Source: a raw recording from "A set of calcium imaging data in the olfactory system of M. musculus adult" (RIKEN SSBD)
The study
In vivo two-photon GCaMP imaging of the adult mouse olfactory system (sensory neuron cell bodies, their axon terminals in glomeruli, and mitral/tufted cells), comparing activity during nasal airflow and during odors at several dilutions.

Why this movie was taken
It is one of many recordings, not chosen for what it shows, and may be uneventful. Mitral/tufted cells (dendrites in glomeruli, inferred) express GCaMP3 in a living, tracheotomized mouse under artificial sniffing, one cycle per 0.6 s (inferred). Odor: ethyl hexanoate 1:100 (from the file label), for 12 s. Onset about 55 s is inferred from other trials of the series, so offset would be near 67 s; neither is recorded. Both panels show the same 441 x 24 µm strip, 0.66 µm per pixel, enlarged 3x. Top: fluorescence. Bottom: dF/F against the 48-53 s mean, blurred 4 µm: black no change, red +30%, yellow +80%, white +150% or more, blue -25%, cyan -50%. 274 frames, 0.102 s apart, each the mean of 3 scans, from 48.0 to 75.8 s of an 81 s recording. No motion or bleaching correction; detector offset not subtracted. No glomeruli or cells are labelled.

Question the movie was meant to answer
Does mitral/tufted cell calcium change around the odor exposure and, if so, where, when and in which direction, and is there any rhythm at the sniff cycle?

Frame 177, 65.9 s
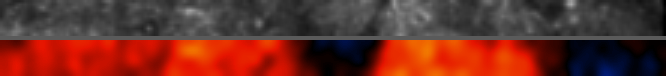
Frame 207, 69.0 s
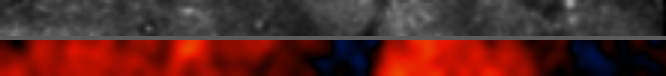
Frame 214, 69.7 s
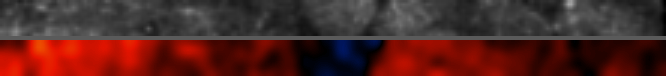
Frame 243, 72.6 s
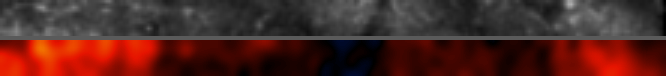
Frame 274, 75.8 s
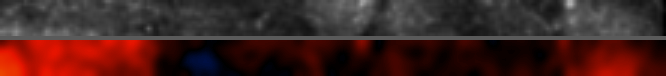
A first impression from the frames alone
Output dendrites silenced during odor return after offset as a sniff-locked plateau above their pre-odor state. Seen: this tuft is excited to about +125%, falls to 1-3% below baseline while its neighbors are still driven, then from about 70 s holds a plateau near +20 to 26% that is still present at 75 s. Its sniff swing is about 11-13%, against 8-9% before odor. Known: off-responses of mitral/tufted glomeruli exist and have been linked to release of odor-evoked inhibition. Inference: the unusual feature is the sequence within one tuft (on, silent, off), with a paced plateau rather than a single rebound burst. This fits a gain that overshoots as inhibition lifts, or residual odor falling through a concentration window in which this receptor drives the tuft without block. The residual-odor idea predicts that the late plateau resembles the response to a weaker dilution.

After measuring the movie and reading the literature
Silenced smell relay fires again after odor ends
In four of four repeats in one patch of mouse brain, one cluster of output-cell dendrites responded to a strong fruity odor, fell silent while the odor was still on, and 2-3 seconds after its estimated end became active again with each artificial sniff, about half a sniff cycle away from its rhythm before the odor.

The tests that would settle the cause (odor trace, weaker dilutions, blank, changed duration, sensory terminals) could not be run. What follows is one tuft in one field, seen in four of four trials.

The first reader described a glomerular tuft that is excited, goes silent while neighbours are still driven, and returns after offset as a sniff-locked plateau. That is in the pixels and larger than stated. In the main movie the core peaks at +254%, reaches -7% near 68 s, and is half way to a +52% plateau at 69.8 s; across trials the plateau is +47 to +55% and half-recovery 69.8-70.1 s. The reported percentages match the neighbouring bright spots. Late shifts are 0.6 um or less, though up to 1.2 um near 64-67 s, so the dip below baseline is less secure than the plateau. Clipping is negligible, and subtracting the adjacent gap keeps the plateau and its phase. Three-scan averaging and smoothing could not create a rise over seconds that neighbours lack, nor a 0.6 s rhythm that was sampled about six times per cycle.

The rhythm adds information. The swing is 15-19% before odor, 3-4% in the silence and 26-29% on the plateau, but the plateau is about half a cycle from the pre-odor rhythm. A plain overshoot of airflow gain predicts the old phase and is disfavoured. The tuft already had the late phase while odor excited it, at 57-61 s.

That fits residual odor, as does slow decay in other glomeruli and a second silenced glomerulus, C, which falls earlier and returns later. But several measurements go against it. C does not return at its own odor phase (1 of 2 match). L2 and M also turn late after offset although their odor phase was near L1's, so late phase is not a private mark of the tuft's odor drive. C's return is only +5 to +9%, and in trial 13 close in time to the tuft's. Release of inhibition, sniff-timed inhibition from L1, or retronasal odor remain open. I put residual odor at about 45%.

The nearest paper opened is PMC11908152, where many output glomeruli rise then fall with concentration; mitral off-responses are known (PMC4219419). Left as new, within passages read, is the sequence with its half-cycle phase. The likely source, Iwata 2017 (inferred), could not be opened and may plot these trials.

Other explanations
1. Disinhibition or rebound in the bulb (about 25%). For: silence with swing nearly gone, delayed rise, known off-responses. Against: long paced plateau. The version with plain overshoot of the pre-odor airflow gain is disfavoured, since phase differs by about half a cycle in 4 of 4 trials.
2. Sniff-locked inhibition from still-active glomeruli such as L1 carving an antiphase swing (about 15%). For: L1 stays near its own phase while all 4 other measured glomerular domains (tuft, L2, C, M) are late. Against: needs separate drive for the raised mean.
3. Retronasal or exhaled odor after offset (about 10%). For: late phase in 4 of 5 domains after offset. Against: L1 does not change; the tuft already had this phase at 57-61 s.
4. Fixed-time, valve or air effect. Not excluded: all movies share timing and odor.
5. Focus, motion, bleaching, bleed-through (under 5%). Late shift 0.6 um or less, neighbours go the other way, local subtraction leaves the effect. No motion correction or structural channel exists; the shift of up to 1.2 um at 64-67 s makes the small below-baseline dip less secure than the plateau.

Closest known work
Nearest opened: PMC11908152 (passages): mitral/tufted glomeruli whose response rises then falls with concentration, nearly half of those recorded, modelled with interglomerular inhibition. Same: dose-window idea in glomerular output. Differs: steady dose curves. Left as new, within what I could read: the on-silent-paced-off sequence in one tuft and its half-cycle phase.

Also opened (passages):
- PMC4219419: mitral cells occasionally show off-responses. No such sequence or phase there.
- PMC3578271: transient off-responses in juxtaglomerular neurons, with latency following odor duration.
- PMC6397952: mitral/tufted units responding to concentration decrements.
- PMC8059884: suppressed calcium nearly always accompanied by suppressed glutamate input; some input returns slowly after offset.
- PMC3610170: apparent offset responses from sniff bursts in awake mice; the regular artificial rhythm here argues against that.
- PMC7378796: sniff-locking and preferred phases, citing Iwata 2017.
- PMC6597857, PMC8127944, PMC12236928: inhalation timing, plumes, concentration; no such sequence in passages read.
- PMC4585128: reduced responses after 30 s odor. PMC5719977: no match for offset terms.

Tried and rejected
- Duplicate frames: none consecutive. Registration failed on a library argument, rerun.
- My first draft gave shifts about tenfold... corrected: a strip pixel is 2 um, so shifts are 0.6 um or less late and up to 1.2 um at 64-67 s, not 0.2 um.
- Bleed-through: disfavoured; the tuft minus its neighbouring gap keeps plateau and phase.
- Clipping: negligible in the tuft.
- Plain gain overshoot: disfavoured by phase.
- Claim that every silenced glomerulus returns at its own odor phase: withdrawn, 1 of 2.
- Phase from an imprecise frequency was replaced by a per-trial fit referenced to L1. L1 stays within about 50 degrees throughout, so the change is not a method drift.
- Blank, duration and dilution tests: not possible.

